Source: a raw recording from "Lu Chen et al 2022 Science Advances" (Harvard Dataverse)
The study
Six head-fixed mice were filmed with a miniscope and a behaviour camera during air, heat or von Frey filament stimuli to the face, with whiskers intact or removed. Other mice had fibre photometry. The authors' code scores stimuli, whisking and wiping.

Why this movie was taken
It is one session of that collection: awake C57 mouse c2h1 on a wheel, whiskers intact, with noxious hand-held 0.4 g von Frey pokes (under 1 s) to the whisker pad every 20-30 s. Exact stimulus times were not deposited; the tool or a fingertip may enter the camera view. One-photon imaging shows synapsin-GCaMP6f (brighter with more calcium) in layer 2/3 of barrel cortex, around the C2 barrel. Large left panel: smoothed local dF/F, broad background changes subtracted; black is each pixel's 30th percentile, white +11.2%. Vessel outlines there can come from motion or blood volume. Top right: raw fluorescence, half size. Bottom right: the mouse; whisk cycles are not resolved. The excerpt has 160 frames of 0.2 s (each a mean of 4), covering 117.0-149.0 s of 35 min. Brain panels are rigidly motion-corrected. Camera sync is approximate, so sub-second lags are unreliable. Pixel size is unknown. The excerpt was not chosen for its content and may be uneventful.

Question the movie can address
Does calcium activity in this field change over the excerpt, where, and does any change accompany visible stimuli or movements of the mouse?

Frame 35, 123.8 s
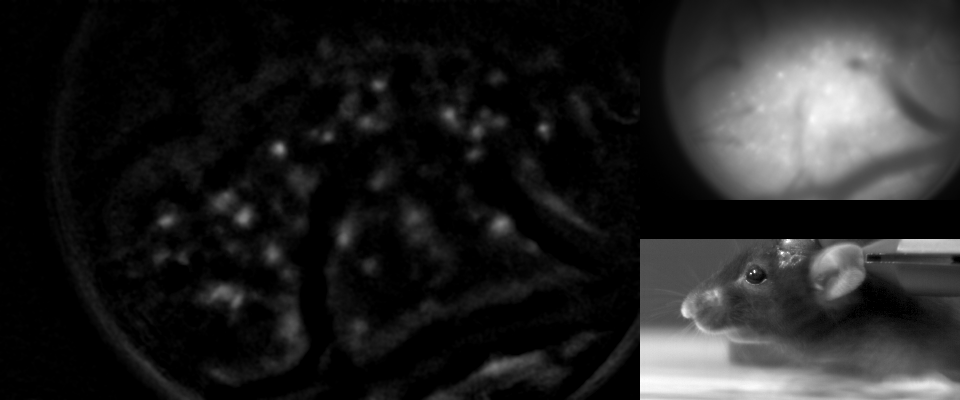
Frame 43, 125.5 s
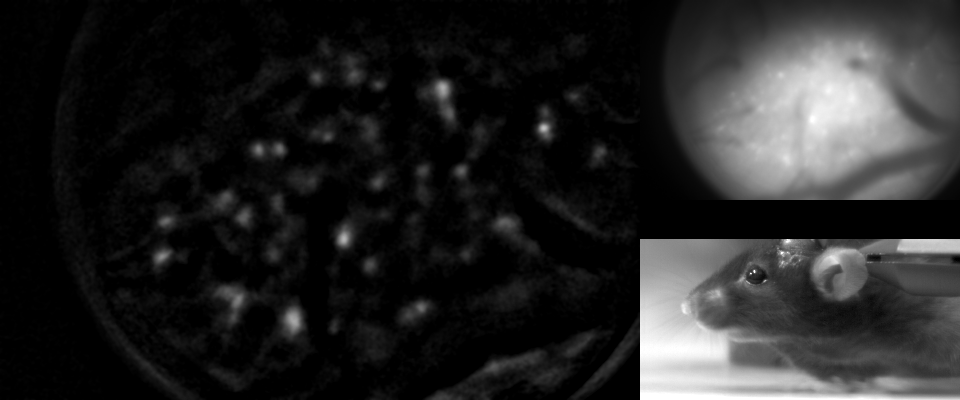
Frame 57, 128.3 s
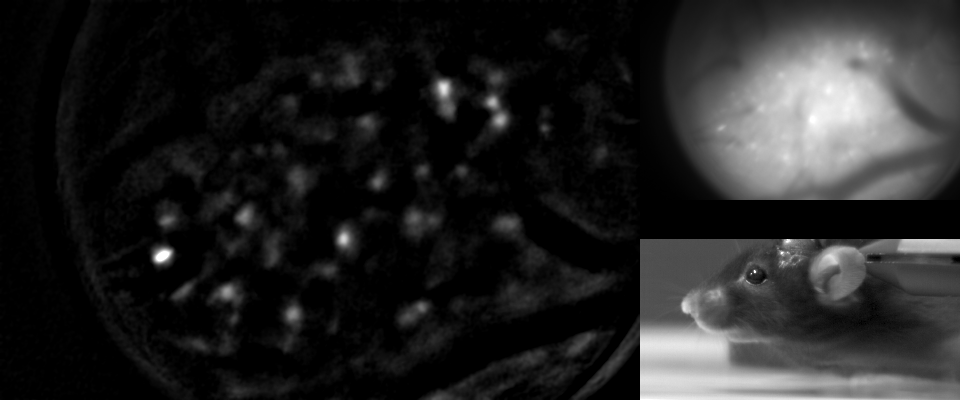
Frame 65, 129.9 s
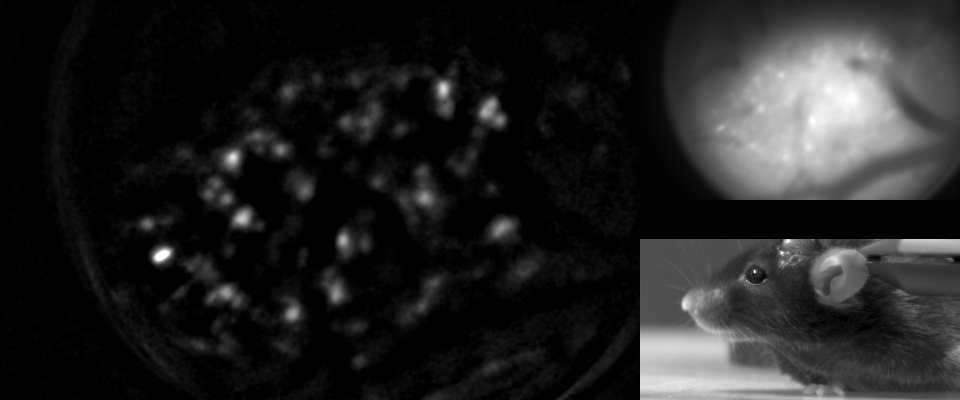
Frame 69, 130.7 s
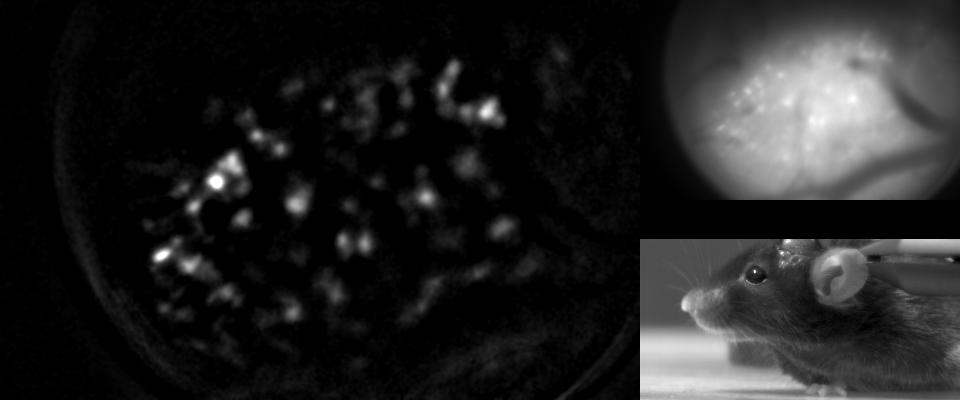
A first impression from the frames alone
A partly repeated set of active sites appears in both running bouts. Seen: comparing 123.8-128.9 s with 142.6-144.4 s by eye, at least four sites recur at the same positions: the far-left cell above the one that later saturates, the left cell that led at 144.0 s, a hazy spot beside the vertical vessel, and a compact spot on the vessel's edge. They are weak or absent at 117-120 s and 136-140 s, when other cells dominate. Notes described each bout but did not link them. Inference: a locomotion- or arousal-linked ensemble could be re-recruited. The main rival is that running moves the brain to the same focal plane and exposes the same cells; the hazy and vessel-edge sites are least secure.

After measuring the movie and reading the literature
Some of the same spots brighten in two runs
In one mouse that was poked on the face and ran twice, about 20 seconds apart, 27 of 174 spots in its whisker cortex were bright in both runs and dim in the two quiet periods before them, but only 6 of the 27 clearly behave like separate active cells, so vessel changes or slight brain movement may explain much of the repeat.

Two tests that the claim most needs cannot be done here: a fluorescence reference that does not depend on calcium, and more than two bouts. The nearest available control came out mostly against a purely cellular reading. The conclusion is therefore narrow.

What is seen. The mouse stands still, a filament touches its snout, and it runs: at 121.0-129.5 s and 141.2-145 s. The first reader saw at least four spots shared by these bouts. All four that I matched to the description repeat, at positions within 1.4 px, and the unclipped raw panel confirms it, so display scaling did not make it; two of them are dimmer rather than absent in quiet. Across 174 sites, 34 are active in both runs, 21.7 expected, and 27 of these are inactive in both earlier quiet windows. Run 1 correlates with late run 2 at 0.43; shuffles allowed to choose their best window reach 0.30. But this is a late-run match: whole bouts correlate at only 0.07.

What might cause it. Running also changes the optics alike in both bouts. The vertical vessel darkens equally, and texture away from cells repeats more strongly, at 0.68. Dropping sites that follow this component lowers the site correlation to 0.29 or 0.10, depending on the cut. The far-left site follows it closely, and the hazy one is diffuse.

Some behaviour does look cellular. Shared sites rise at different times and decay over 0.4-3.4 s. When the optics step at 121.0 s, earlier cells do not vanish together: 7 of 29 lose over 30%, against 8 of 29 just before. By fixed criteria, 6 of 27 shared sites behave as separate cells, including only one of the four named, the compact spot beside the vessel; 21 do not pass. I put a mainly calcium explanation at about even odds, optical exposure at about one third.

Running, arousal, whisking and poke after-effects are not separable, since both bouts followed a poke. The match persists well beyond the first two seconds and ends with each run, which favours the running state over the poke itself.

Other movies give little support: one of five is clearly similar, two equivocal, two negative.

Nearest known work: about a third of layer 2/3 barrel-cortex neurons increase at run onset (PMC6565743). Cells brightening in both runs would be expected from that. A specially re-recruited ensemble is not shown. The source paper could not be reached. The full 35-min recording, with many runs, would decide.

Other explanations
1. Optical exposure (same displacement, focus or vessel dilation each time), about 35% as the main cause. For: vertical-vessel contrast 0.067-0.072 in quiet, 0.106-0.107 in both runs; non-cell texture r=0.68 run to run; field edge shifts 1-1.5 half-size px at 121 s; site 71 tracks the optical component at 0.88; 108 is diffuse. The optical state and the site match also rise and fall together in run 2. Against: staggered individual traces, no collective switch-off at the step, and quiet windows 1 and 2 share no fixed set (19 against 16.3 expected), though quiet 2 and 3 do (26 against 17.7, p=0.0035). Non-cell texture contains neuropil and out-of-focus calcium, so it is not a clean control.

2. Response to the poke, its after-effects or arousal rather than running, about 10%. For: 2 of 2 bouts follow a filament contact. Against: 123.5-129.3 s, well after the poke, still resembles run 2 (r 0.32-0.39), and the match ends with each run. Running, whisking and arousal are not separable; every bout was poked.

3. Chance similarity of drifting activity, about 5%. For: two bouts only, whole-bout r=0.07. Against: window-corrected shuffles (max 0.30 against 0.43). Circular shifts destroy shared timing, so this null is lenient.

Processing: 4-frame averaging, smoothing, background subtraction and the 30th-percentile floor can create sharp quiet zeros and halos, but the raw panel shows the same repeat (0.45). The 32-s excerpt limits the sample to two bouts and may make the repeat look special.

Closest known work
Nearest opened: PMC6565743 (passages read), calcium imaging in barrel cortex of head-fixed running mice. About 32% of layer 2/3 neurons increase significantly at run onset without touch, for seconds. Same: area, layer, running. Differs: two-photon, virtual reality, no poke; the passages read do not report bout-to-bout membership, though run-onset averages imply repeated responses. Left as new: only a single-animal example of partly repeated sites in two poke-preceded runs.

PMC7318612 (passages read): axial shifts of several microns and running-linked focal-plane change alter brightness; this is the main artefact concern. Differs: two-photon synapses, visual cortex; larger structures such as somata are said to be less affected.

PMC9243138 (passages read): noxious heat to the whisker pad makes head-fixed mice speed up, like the poke-then-run sequence; no recurring running set in the passages read.

PMC8376248 (abstract only): visual-cortex ensembles recur over weeks; different area, timescale and method.

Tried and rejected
Regressing vessel depth, sharpness or non-cell components from each site turned the run-run correlation negative (-0.39 to -0.83). This went against the reading; I give it little weight because, with two bouts, any run-locked regressor also removes running activity and pushes residuals to opposite signs. The first vertical edge measure was too noisy. Whole-frame correlation includes vessels and was replaced by sites. My first report spoke of 'many' calcium-like sites; the count is 6 of 27, so that was withdrawn.

